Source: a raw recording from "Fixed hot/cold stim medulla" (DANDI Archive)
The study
The authors image the medulla (hindbrain) of live larval zebrafish by two-photon microscopy while the water flowing past is warmed and cooled, to ask how its neurons represent hot and cold.

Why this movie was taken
It is one of many optical planes recorded one after another, each during its own run of the same roughly 18 min temperature sequence; it was not selected for its content. The larva is 5 days old, nac -/-; Elavl3-H2B:GCaMP6s (the subject ID also says "vglut"; the genotype field does not). Small spots are neuronal nuclei, brighter when calcium rises. There is one grey panel, 0.893 µm per pixel, about 400 µm wide; neighbouring regions may be included and orientation is not given. It has 171 frames, 0-1068 s, each a 6.3 s average of 15 raw frames, so fast events are blurred. Contrast is fixed; motion and bleaching are uncorrected, and focus may drift. Approximate temperatures: 24.8 °C at start; 19.2 at 78 s; 24.7 at 105 s; 30.1 at 163 s; 28.5 at 195 s; 33.3 at 226 s; 31.8 at 318 s; 18.6 at 418 s, held to 498 s; 25 from 543 to 627 s; 31.9 from 661 to 733 s; 24.5 at 866 s; 18.5 from 925 to 970 s; 28.2 at 1007 s; 25.3 at 1051 s; 29.6 at end.

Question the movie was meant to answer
Does nuclear calcium fluorescence in this plane change with water temperature, and if so where and when?

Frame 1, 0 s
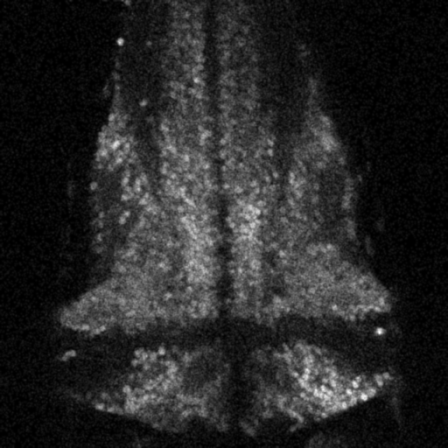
This plane cuts through the larva's hindbrain, which turns sensory input into swimming and turning commands. Two columns of packed neuronal nuclei flank a dark, cell-poor midline. The narrow end is probably caudal, toward the spinal cord, with the brainstem widening rostrally. Dark strips beside the columns are probably neuropil, whose axons and dendrites lack the histone-tethered sensor. Across a dark gap beyond the wide end lie two brighter, dense cell groups, possibly a neighbouring midbrain or cerebellar region; their identity is uncertain.

In other larval zebrafish work, trigeminal and somatosensory neurons carry temperature signals into the hindbrain, where some cells follow temperature itself and others its rate of change. Firing admits calcium, which reaches the nucleus and brightens GCaMP6s over seconds. The coming warming and cooling tests whether cells here prefer heat, cold or change.

At 24.8 °C the brain is in its starting state, before the first cooling. Nuclei glow unevenly, with brighter clusters beside the midline, along the lateral margin and in the group beyond the gap, more so on one side. One frame cannot show whether these cells are active: sensor expression, depth or a tilted section could produce the same differences.

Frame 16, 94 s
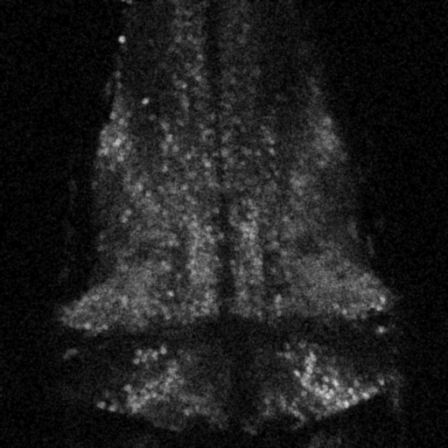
The larva's brain brightens regionally as the first cooling deepens. Nuclear GCaMP signal first slips by about a sixth over 40 s, then climbs from about 50 s (near 22 °C) to about 80 s (just past the 19.2 °C trough). The broad wide-end regions gain roughly a quarter to a third and the groups beyond the gap about a tenth, while the columns beside the midline, already bright at 24.8 °C, barely change. Some of the clearest gains are in single nuclei at the lateral tips of the wide end.

Cold-driven neurons, or neurons released from inhibition, could produce this. A cooler sensor may glow slightly more, but that should affect all nuclei alike, and this gain is uneven.

From 88 s, about 10 s into rewarming, signal falls 20-30% almost everywhere by 94 s, including in those tips. Losing cold drive, or inhibition by warming, could do this. Most nuclei keep their places, so the tissue has not moved far in depth, although a shift of a micrometre or two could add to it. The same nuclei repeating in later cycles would strengthen a neural reading.

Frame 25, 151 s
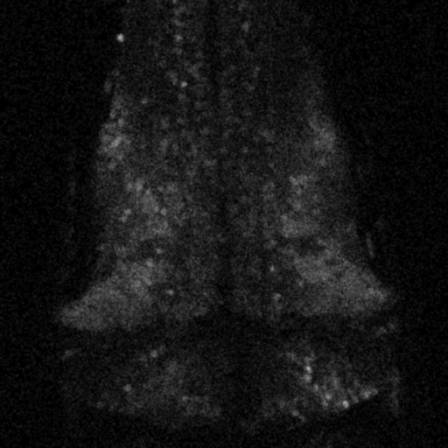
As the water returns to about 24.8 °C, holds there until 136 s and then warms to about 28 °C, the hindbrain quietens and shows no widespread heat activation. The columns beside the midline lose about 70% of their nuclear GCaMP signal, much of it by 113-126 s, before the water exceeds its starting temperature. The groups beyond the gap lose about half on the more medial side, while tissue lateral to the columns loses only about a quarter.

This selective loss suits neurons losing cold drive or being inhibited during rewarming, and uniform bleaching cannot explain it. Many nuclei that remain visible keep their places, so the columns seem to dim rather than leave the plane. A shift of a micrometre or two, fewer photons and a dimmer warm sensor could still contribute.

Against this decline, two adjacent nuclei at the lateral edge of one column brighten from about 119 to 138 s, while the temperature is steady, and fade by 145-151 s as warming resumes. They therefore do not report the rise in temperature itself; spontaneous firing or a delayed response is more likely.

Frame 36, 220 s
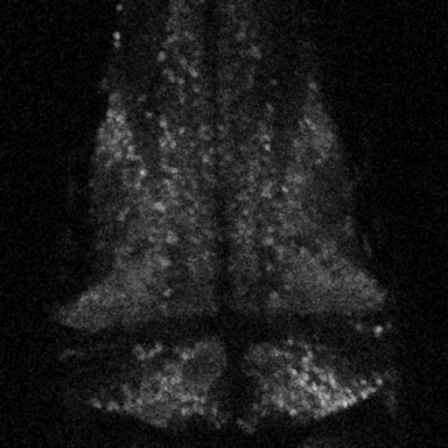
Heat recruits selected neurons before any mass response. At the first peak near 30 °C, the two column nuclei from 126-138 s brighten again at 163 s, joined by a third at 170 s and by a short chain of nuclei in the matching place across the midline. They stay bright while the water cools slightly to 28.5 °C. Their bilateral placement and timing make them good warmth-responsive candidates, but they also glowed at the start, so they need not be specific to heat.

As the water climbs toward 33 °C, the groups beyond the gap change next: medial signal rises within one 6 s step, between 195 and 201 s, by about 80% on one side and 30% on the other. By 220 s nuclei in the caudal columns, midline columns and lateral clusters are brighter too. Bleaching cannot do this, whereas heat-driven or arousal-related firing could.

The sharp medial borders and rounded, nucleus-poor core revealed beyond the gap, probably neuropil, need no large change of focus: the nuclei around them match those seen at the start. The broad wide-end regions barely change.

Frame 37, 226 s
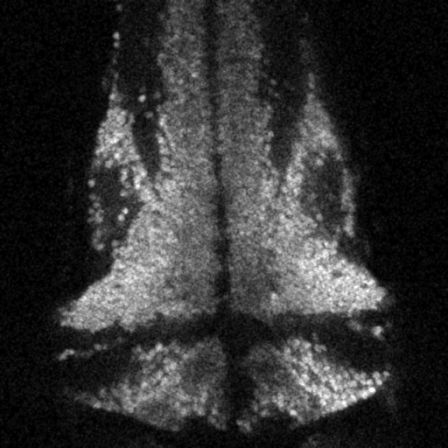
Nuclear GCaMP signal jumps across almost the whole hindbrain within one 6 s step, as the water reaches its 33.3 °C peak. The broad wide-end regions, quiet until now, rise about fourfold, and the columns about two and a half times. The groups beyond the gap, which led, still rise by roughly 60-80%. This is the clearest candidate heat response so far, but its uniformity suggests mass recruitment rather than a few tuned cells. Strong heat-driven arousal could do this, as could seizure-like synchrony. In other work, larvae with reduced scn1Lab, a sodium-channel gene, were harmed by a jump to 39 °C (PMC4428833), much hotter than here, so the comparison is loose.

Calcium is the likelier cause of the jump. The outer borders and midline stay in place, and isolated nuclei such as a pair beside one lateral neuropil pocket, visible at the same site since the start, simply become several times brighter. Nuclei ringing the pockets rise four- to fivefold while the pocket interiors rise far less. Some column nuclei can no longer be picked out among equally bright neighbours. Gradual fading in a fixed pattern would support calcium further.

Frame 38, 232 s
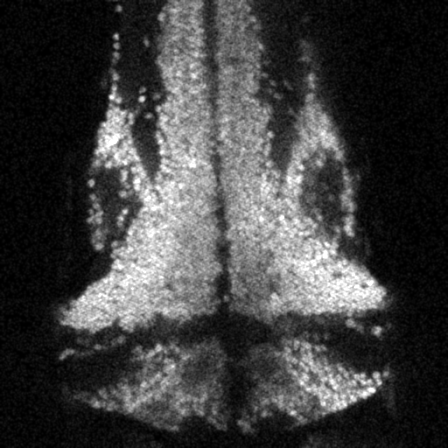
The hindbrain's nuclear GCaMP signal keeps climbing although the water has already reached its roughly 33 °C peak. The caudal columns double within this 6 s step and the columns beside the midline gain about 70%, on both sides. The broad regions at the wide end, which led the previous step, gain only about a quarter to a third, and the groups beyond the gap hold steady. Recruitment therefore appears to run from those groups to the wide end and then caudally, over roughly 25-35 s. That is far slower than synaptic conduction; it could reflect spreading seizure-like or arousal-related activity, with slow nuclear calcium build-up adding lag.

The midline, column borders and dark neuropil strips stay in place while the nuclei between them brighten, and the pair beside one lateral pocket holds position and brightens slightly. Sliding through focus would be expected to replace nuclei rather than brighten the same ones, so calcium remains the simpler explanation of the sequence, although 6 s averages cannot resolve a travelling front.

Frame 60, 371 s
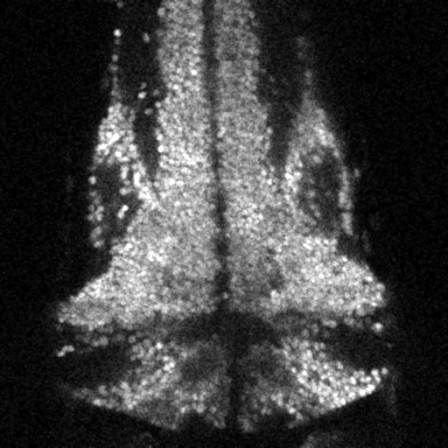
The hindbrain recovers only partly from its mass brightening, then brightens again as the water cools. While the water stays near 32-33 °C, nuclear GCaMP signal declines slowly to about 320-327 s, by roughly a fifth in the broad wide-end regions and a tenth in the columns and groups beyond the gap, in a fixed pattern. That fits calcium subsiding as firing adapts, although bleaching would also fade a fixed pattern.

From about 327 s the fall reverses. By 371 s, with the water back near 25 °C, the columns and wide end have regained about 15% and the groups beyond the gap up to 25%. Bleaching cannot do this. A cooler sensor may shine more, but the uneven gain suggests that cooling also drives some neurons, especially beyond the gap and in a patch beside the midline.

Nuclear GCaMP6s normally decays over seconds, so this long plateau needs continued firing or sustained high calcium, and it argues against a simple readout of heat. The nuclei seen at the start of the recording are largely the same ones that stay bright here, so a lasting jump to another depth is unlikely.

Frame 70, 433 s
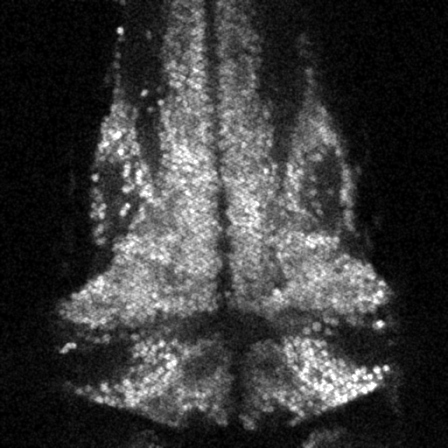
As the water falls toward 18.6 °C the hindbrain's neurons diverge. Nuclear GCaMP signal keeps rising until about 415 s in the strips beside the midline, by about a tenth, and in the groups beyond the gap, by 10-20%. Tissue just lateral to the strips dims from the outset, and the caudal columns slip from about 390 s. Once the water reaches its minimum the wide end falls too, by about 15% between 415 and 433 s, and the lateral clusters and caudal columns fall faster, while the groups beyond the gap hold.

Neurons in the strips and beyond the gap could therefore be driven by cooling, superimposed on a slower recovery from the heat-associated activation. A brighter sensor in the cold may add to the rise, but it cannot make neighbouring regions change in opposite directions.

Both columns remain well filled some 200 s after the jump and about 14 °C cooler, so heat alone cannot be maintaining the signal; prolonged activity or slow calcium clearance could. The tissue creeps slowly within the plane, but most nuclei can still be matched, so the late dimming is probably a real fall in fluorescence rather than lost focus.

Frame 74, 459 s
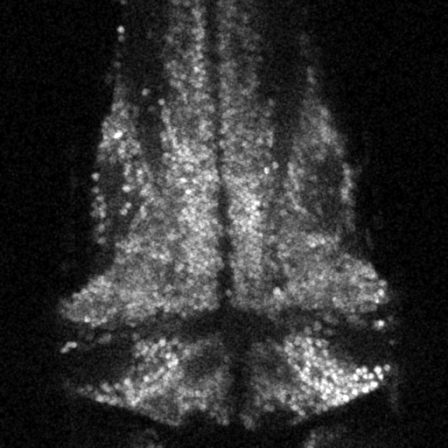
During the steady cold hold the hindbrain loses nuclear GCaMP signal selectively. Over about 25 s the caudal columns, the tissue lateral to the midline strips and the broad wide-end regions dim by a quarter to a third, and the ring of cells around the lateral neuropil pockets dims as well. The patches beside the midline and the groups beyond the gap lose only about a tenth, on both sides. With the water near 18.6 °C throughout, a direct temperature effect on the sensor cannot explain this, and bleaching alone should be less patchy.

The midline patches fade slowly rather than rise, so they could be neurons with a sustained, adapting cold drive, or simply the slowest to lose the earlier activation. A few single nuclei within and beside the columns stand out from about 440 s and persist, perhaps newly active or just unmasked as their neighbours dim.

The main borders, midline and most resolvable nuclei stay put, including those beside the pockets, which favours falling calcium. A small depth drift cannot be excluded but need not explain the pattern.

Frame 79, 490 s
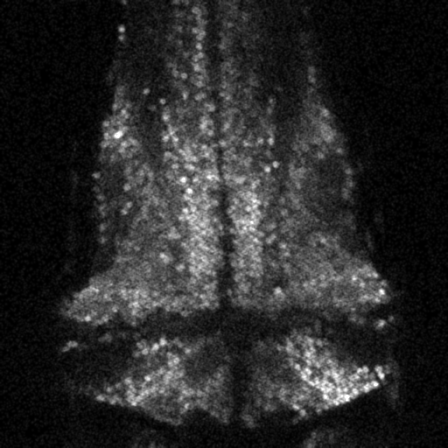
The hindbrain's calcium signal keeps receding during the steady cold hold, and two narrow strips of neurons flanking the midline increasingly stand out. They dim by 11-14%, whereas their lateral neighbours and the caudal columns dim by about 30%, with no sudden step, leaving fairly straight edges on both sides. In other larval zebrafish work, hindbrain neurons of similar form lie in columns that make up a developmental and functional ground plan (PMC4978520), so each strip may be one such class, either kept active by cold or simply brighter at rest. Similar strips were bright at the very start, at 24.8 °C before any cooling, which favours a high resting signal or tonic firing over a purely cold-driven one.

The caudal columns thin into single nuclei, and a few bright ones in and beside the columns persist in place, which suggests lasting activity or high expression. The groups beyond the gap lose about a fifth, most visibly medially. The rings around the lateral pockets fade into the neuropil background as their nuclei dim, and the remaining nuclei keep their places. Rewarming will test whether the strips fade.

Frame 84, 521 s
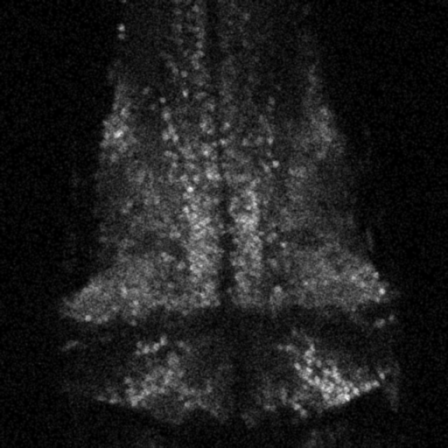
As the water rewarms from about 18.6 toward 22 °C, the hindbrain loses nuclear GCaMP signal almost everywhere, slowly at first and faster from about 509 s, some 10 s after rewarming starts. By 521 s the midline strips have lost about 30%, like their lateral neighbours and the wide end, so rewarming does not single them out, which weakens the idea that cold alone was driving them. The caudal columns and the groups beyond the gap lose most, about 40%; the lateral nuclei on one side beyond the gap stay visible mainly because they began brighter.

The first rewarming also brought a steep, broad decline after about 10 s. Neurons inhibited by warming, or losing cold drive, could produce that repeat.

The nuclei ringing the lateral neuropil pockets fall toward the level of the neuropil, which itself darkens slightly, so the pockets lose their outline and dark bands become noticeable across the lateral regions. Because most nuclei can still be matched in place, falling fluorescence probably explains much of this. A small depth shift and a dimmer, warmer sensor may add to it.

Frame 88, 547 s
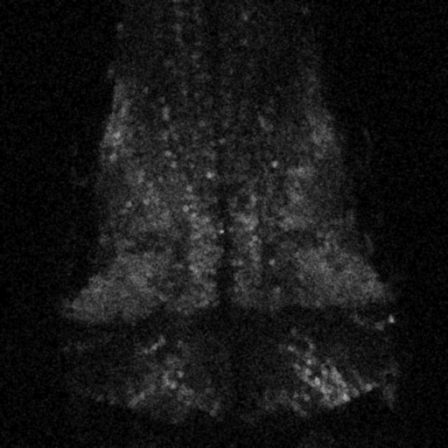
The hindbrain's midline strips now lose most of their advantage over their neighbours as the water warms from about 22 to 25 °C. Nuclear GCaMP signal halves in both strips, and falls almost as much in the caudal columns and the groups beyond the gap. The broad wide-end regions lose a little under 40%, while the tissue just lateral to the strips loses only 15-20%. This qualifies my 521 s note: the strips do fade preferentially, only late in rewarming. The order resembles the first rewarming, when the columns beside the midline faded near 25 °C and their lateral neighbours were spared. Neurons losing cold drive, or inhibited by warming, could produce that repeat, whereas a uniformly dimmer sensor could not.

Several isolated nuclei in and beside the columns hold position, and the pattern of faint nuclei repeats that of the first rewarming, so a large shift is unlikely. One ambiguous sign is a small bright spot in the midline from 540 s, also present in the earlier warm period: it could be a cell becoming active or one entering focus by a micrometre or two. The coming 25 °C hold should show whether the fading stops with the temperature change.

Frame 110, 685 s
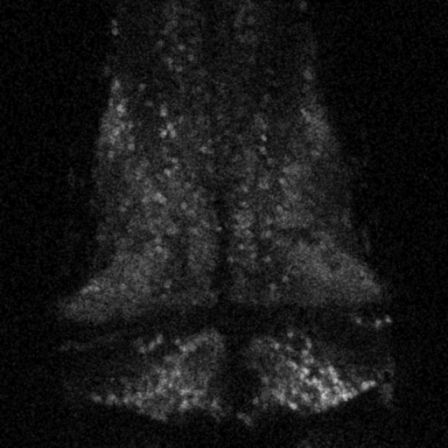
The larva's brain goes quiet, and then heat reactivates selected neurons before the whole. Fading does not stop with the temperature change: through the 25 °C hold nuclear GCaMP signal keeps falling in the midline strips and the groups beyond the gap, reaching a low near 647-653 s. Slowly decaying activity or bleaching could cause this; temperature alone cannot.

At 660-666 s, as the water reaches about 32 °C, single nuclei brighten along the rim beyond the gap and in the columns. They include the same three nuclei at the edge of one column, and the short chain across the midline, that lit at 163-170 s. This repeat in the same cells makes them the best warmth-responsive candidates so far, though bright spells at cooler temperatures show they are not specific to heat. By 685 s, with temperature steady, the groups beyond the gap have risen about threefold, the midline strips have doubled and the caudal columns partly recover, while the wide end gains only about a tenth.

The groups beyond the gap also led the first heating. Their medial borders and rounded core return because the surrounding nuclei brighten in place, so a repeated heat or arousal response now seems likelier than a focus shift.

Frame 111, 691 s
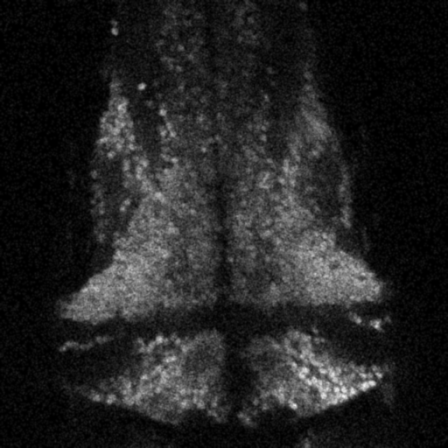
The hindbrain repeats its mass jump within one 6 s step, about 30 s after the water reached roughly 32 °C and while it stays there. The broad wide-end regions again lead within the hindbrain, rising nearly threefold; the groups beyond the gap, which had brightened first, gain a further 50-75%. The caudal columns gain only about a third and have not yet joined strongly. That repeated order strengthens the link with sustained heat, and the delay could reflect arousal or seizure-like activity building to a threshold rather than neurons reading temperature directly.

Chains of nuclei reappear around the lateral neuropil pockets at the sites where they were seen in the first heating, rising two- to threefold, and the pair beside one pocket brightens in place. The pocket interiors and adjoining neuropil strip do not darken in absolute terms; they look darker because the nuclei around them brighten. The small cluster at the column edge stays bright and is simply overtaken by its neighbours. All of this favours rising nuclear calcium, with no need for a sudden large shift in depth.

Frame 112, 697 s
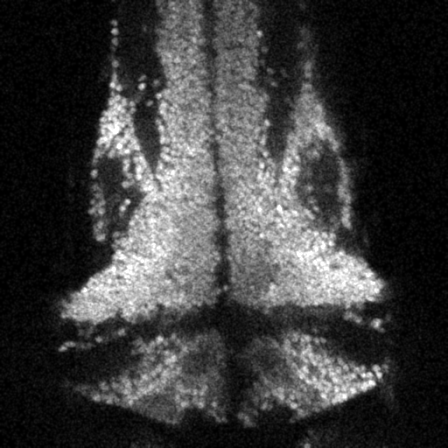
Calcium probably surges through nearly all the hindbrain's neurons while the water stays near 32 °C. Within one 6 s step the caudal columns brighten almost fivefold and the strips flanking the midline almost threefold, narrowing the dark midline to a thin cleft. The wide end doubles, while the groups beyond the gap gain only 10-30%. The 226-232 s order therefore repeats: wide end first, caudal columns second.

Such uniform recruitment looks unlike a few heat-tuned cells. I suspect seizure-like firing or spreading depolarization, a slow wave of mass ion-gradient collapse. Crossing roughly 250 µm in 6-12 s matches the millimetres per minute known for such waves in other vertebrate brains, though no travelling front is resolved and calcium alone cannot separate the two.

The pocket pair, lone strip nucleus and lateral outlines hold position, and the nuclei visible now match those of the first mass brightening more than 450 s earlier. A passing shift in depth would hardly restore the same cells twice, so calcium is the likelier cause, although small movement or tissue swelling may still contribute.

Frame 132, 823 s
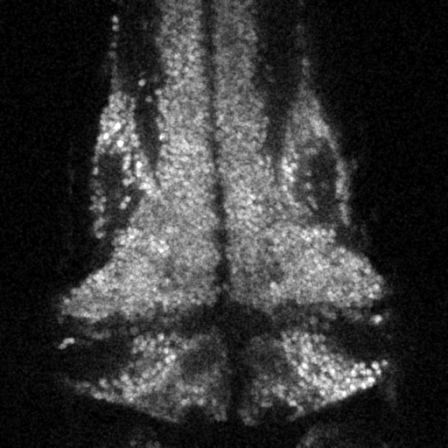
The hindbrain's recovery from its mass brightening again stalls and partly reverses during cooling. While the water is still near 32 °C, nuclear GCaMP signal slips by about 10-20% to about 730 s. Then, as the water cools to about 27 °C, the caudal columns regain about 16%, the groups beyond the gap 10-20% and the midline strips about 8% by 792 s, while the wide end stays flat. The clear fall starts only near 800 s, at about 26 °C, and by 823 s (about 25.3 °C) it has removed a sixth from the wide end and the tissue lateral to the strips.

The first cooling after heat brought a similar rebound, so cooling-driven neurons are plausible, with a slightly brighter sensor in cooler water adding to it. Bleaching cannot do this. Two minutes is too long for GCaMP6s decay alone, so continued firing or slow ion recovery probably sustains the signal.

The even glow breaks up into distinguishable nuclei, as expected if a shared calcium load clears and leaves cell-to-cell differences in firing or sensor level. Patches beside the midline begin to stand out as their neighbours fade. The midline, pockets and pocket pair stay put, favouring calcium.

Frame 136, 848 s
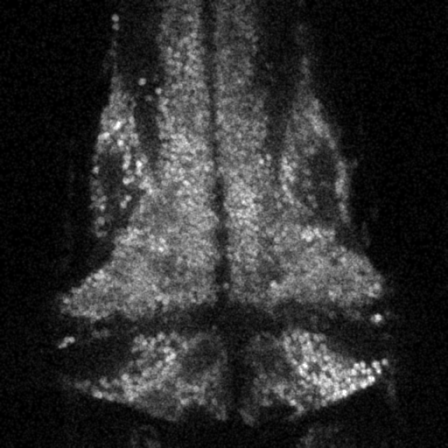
The hindbrain keeps recovering as the water drifts from about 25.3 to 24.9 °C, and its neurons do so unequally. Nuclear GCaMP signal falls by a quarter to a third in the caudal columns, the broad wide-end regions and the tissue lateral to the midline. The strips flanking the midline lose only 6-9% and now outshine their lateral neighbours on both sides, most clearly on one, with a fairly straight lateral edge. The groups beyond the gap also lose only about a tenth.

The strips emerge here well above the cold range, so sustained cold is not needed to reveal them. This weakens the cold-drive idea from the cold hold: these neurons are probably slower to clear the shared activation or brighter at rest, as the similar strips at the start of the recording suggest. Sensitivity to falling temperature remains possible.

The temperature hardly changes during this step, so a direct effect on the sensor cannot cause the large losses. The pocket pair and midline hold position and most nuclei can be matched to those before, favouring falling calcium; a small depth drift would be a lesser contributor.

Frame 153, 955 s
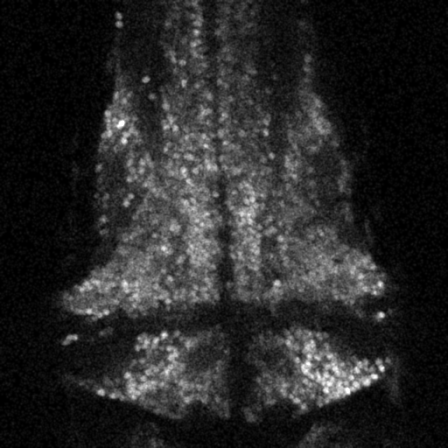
The hindbrain first sheds more of its mass calcium signal, then brightens again with cold. As the water cools from about 24.9 °C, nuclear GCaMP falls until about 886-898 s. From then, with the water passing about 21 °C, it reverses: by 924-936 s the broad wide-end regions regain 20-27%, the groups beyond the gap 13-19% and one lateral cluster about 15%, while the strips gain only 3% and the caudal columns none. Signal then slips again during the 18.5 °C hold.

The first cooling raised the same regions in nearly the same proportions, and many of the same nuclei, including some at the lateral tips of the wide end. That makes cold-driven firing, or release from inhibition, a real candidate, with an early peak that adapts. The unevenness argues against a brighter sensor alone.

Straight-edged strips now stand out on both sides. They overtook their neighbours about 190 s after the first jump, in 18.6 °C water, but about 140 s after the second, near 25 °C, so neither a fixed delay nor a fixed temperature explains them.

The midline and pocket pair persist and nuclei keep their places as the tissue creeps within the plane. Rewarming should dim genuine cold cells.

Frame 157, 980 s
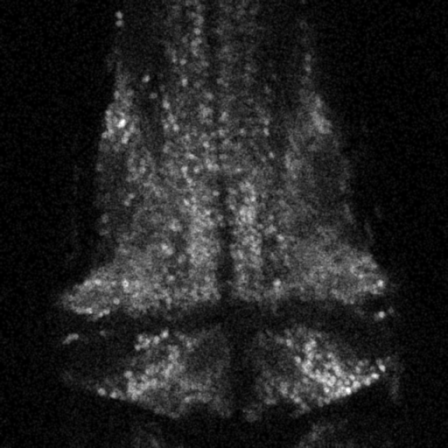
The hindbrain and the groups beyond the gap lose nuclear GCaMP signal, slowly during the last of the cold hold and then more steeply between 974 and 980 s, about 10 s into rewarming, when the water has warmed only to about 19.5 °C. Both earlier rewarmings from cold also brought a faster decline about 10 s in, so the response is tied to the start of warming rather than to one temperature. Neurons losing cold drive, or inhibited by warming, could cause it.

The cold candidates pass their test only partly. Nuclei beyond the gap dim on rewarming, especially medially, but they had begun to fade while the water was still near 18.5 °C, as adapting cold responses would. The bright lateral-cluster nucleus and the lateral tips of the wide end weaken too, and so does most of the hindbrain, by about 15-20% overall, so the loss is not selective. The midline strips fade slightly less and still stand out.

Nuclei lining the lateral pockets dim toward the neuropil level, while the pocket pair, dimmer now, holds its place. Falling calcium fits this; a small thermal shift in focus could add to it.

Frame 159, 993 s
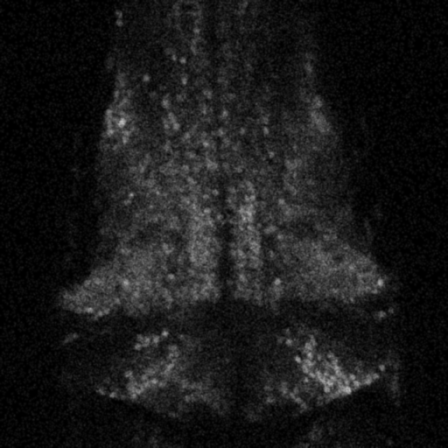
The hindbrain keeps losing nuclear GCaMP signal as the water warms from about 19.5 to 23.7 °C, repeating the broad decline of the two earlier rewarmings. Within about 13 s the groups beyond the gap lose some 40-45% and the caudal columns about 40%, while the wide end, midline strips and lateral clusters lose roughly a third. The nuclei that lose most are largely the same as in the earlier rewarmings, as expected if warming inhibits particular neurons or removes their cold drive. The lateral nuclei beyond the gap fade in step with the medial ones but remain visible because they began brighter; a cold preference there is supported only by the repetition, not by selectivity.

Nuclei outlining the lateral pockets and wide-end tips sink toward the surrounding haze, and dark bands return across the lateral regions, as before. The pocket pair, the bright lateral-cluster nucleus and a nucleus at the wide-end margin hold position while the first two dim, so falling fluorescence is the simpler reading. A reproducible, warming-linked shift of a micrometre or two and a dimmer warm sensor remain possible contributors, since either would also repeat with temperature.

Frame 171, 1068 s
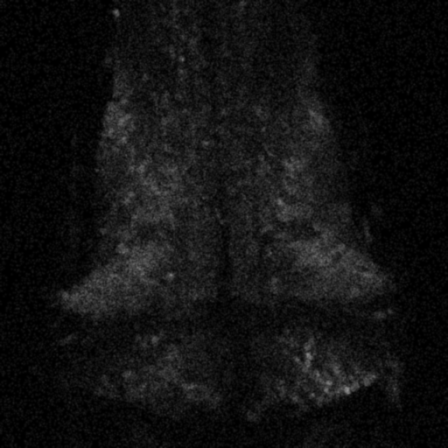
The hindbrain ends the recording about as dim as its previous low near 650 s. The midline strips lose almost half their nuclear GCaMP signal between 993 and 1005 s, as the water warms from 23.7 to nearly 28 °C, repeating their late-rewarming fade, while the tissue just lateral to them loses only about 15-20%. Neurons inhibited by warming could do this. A lone midline spot sharpens from 1005 to 1043 s, at the site where it appeared in both earlier warm periods; it could be a cell active when its neighbours are quiet, or a sign of a small repeatable shift in depth.

During the slight cooling to 25.3 °C signal recovers by only about a tenth, not selectively in the strips, then falls again by 1068 s at 29.6 °C, hinting at reversible temperature dependence.

No mass jump occurs, as at the first 30.1 °C peak, and the column-edge nuclei that lit in both earlier warm periods do so only weakly, if at all. The water here stayed below 30 °C, so a threshold above that would explain both, though brief exposure could too. This plane therefore changes with temperature in repeatable ways, but specific hot or cold tuning remains unproven.

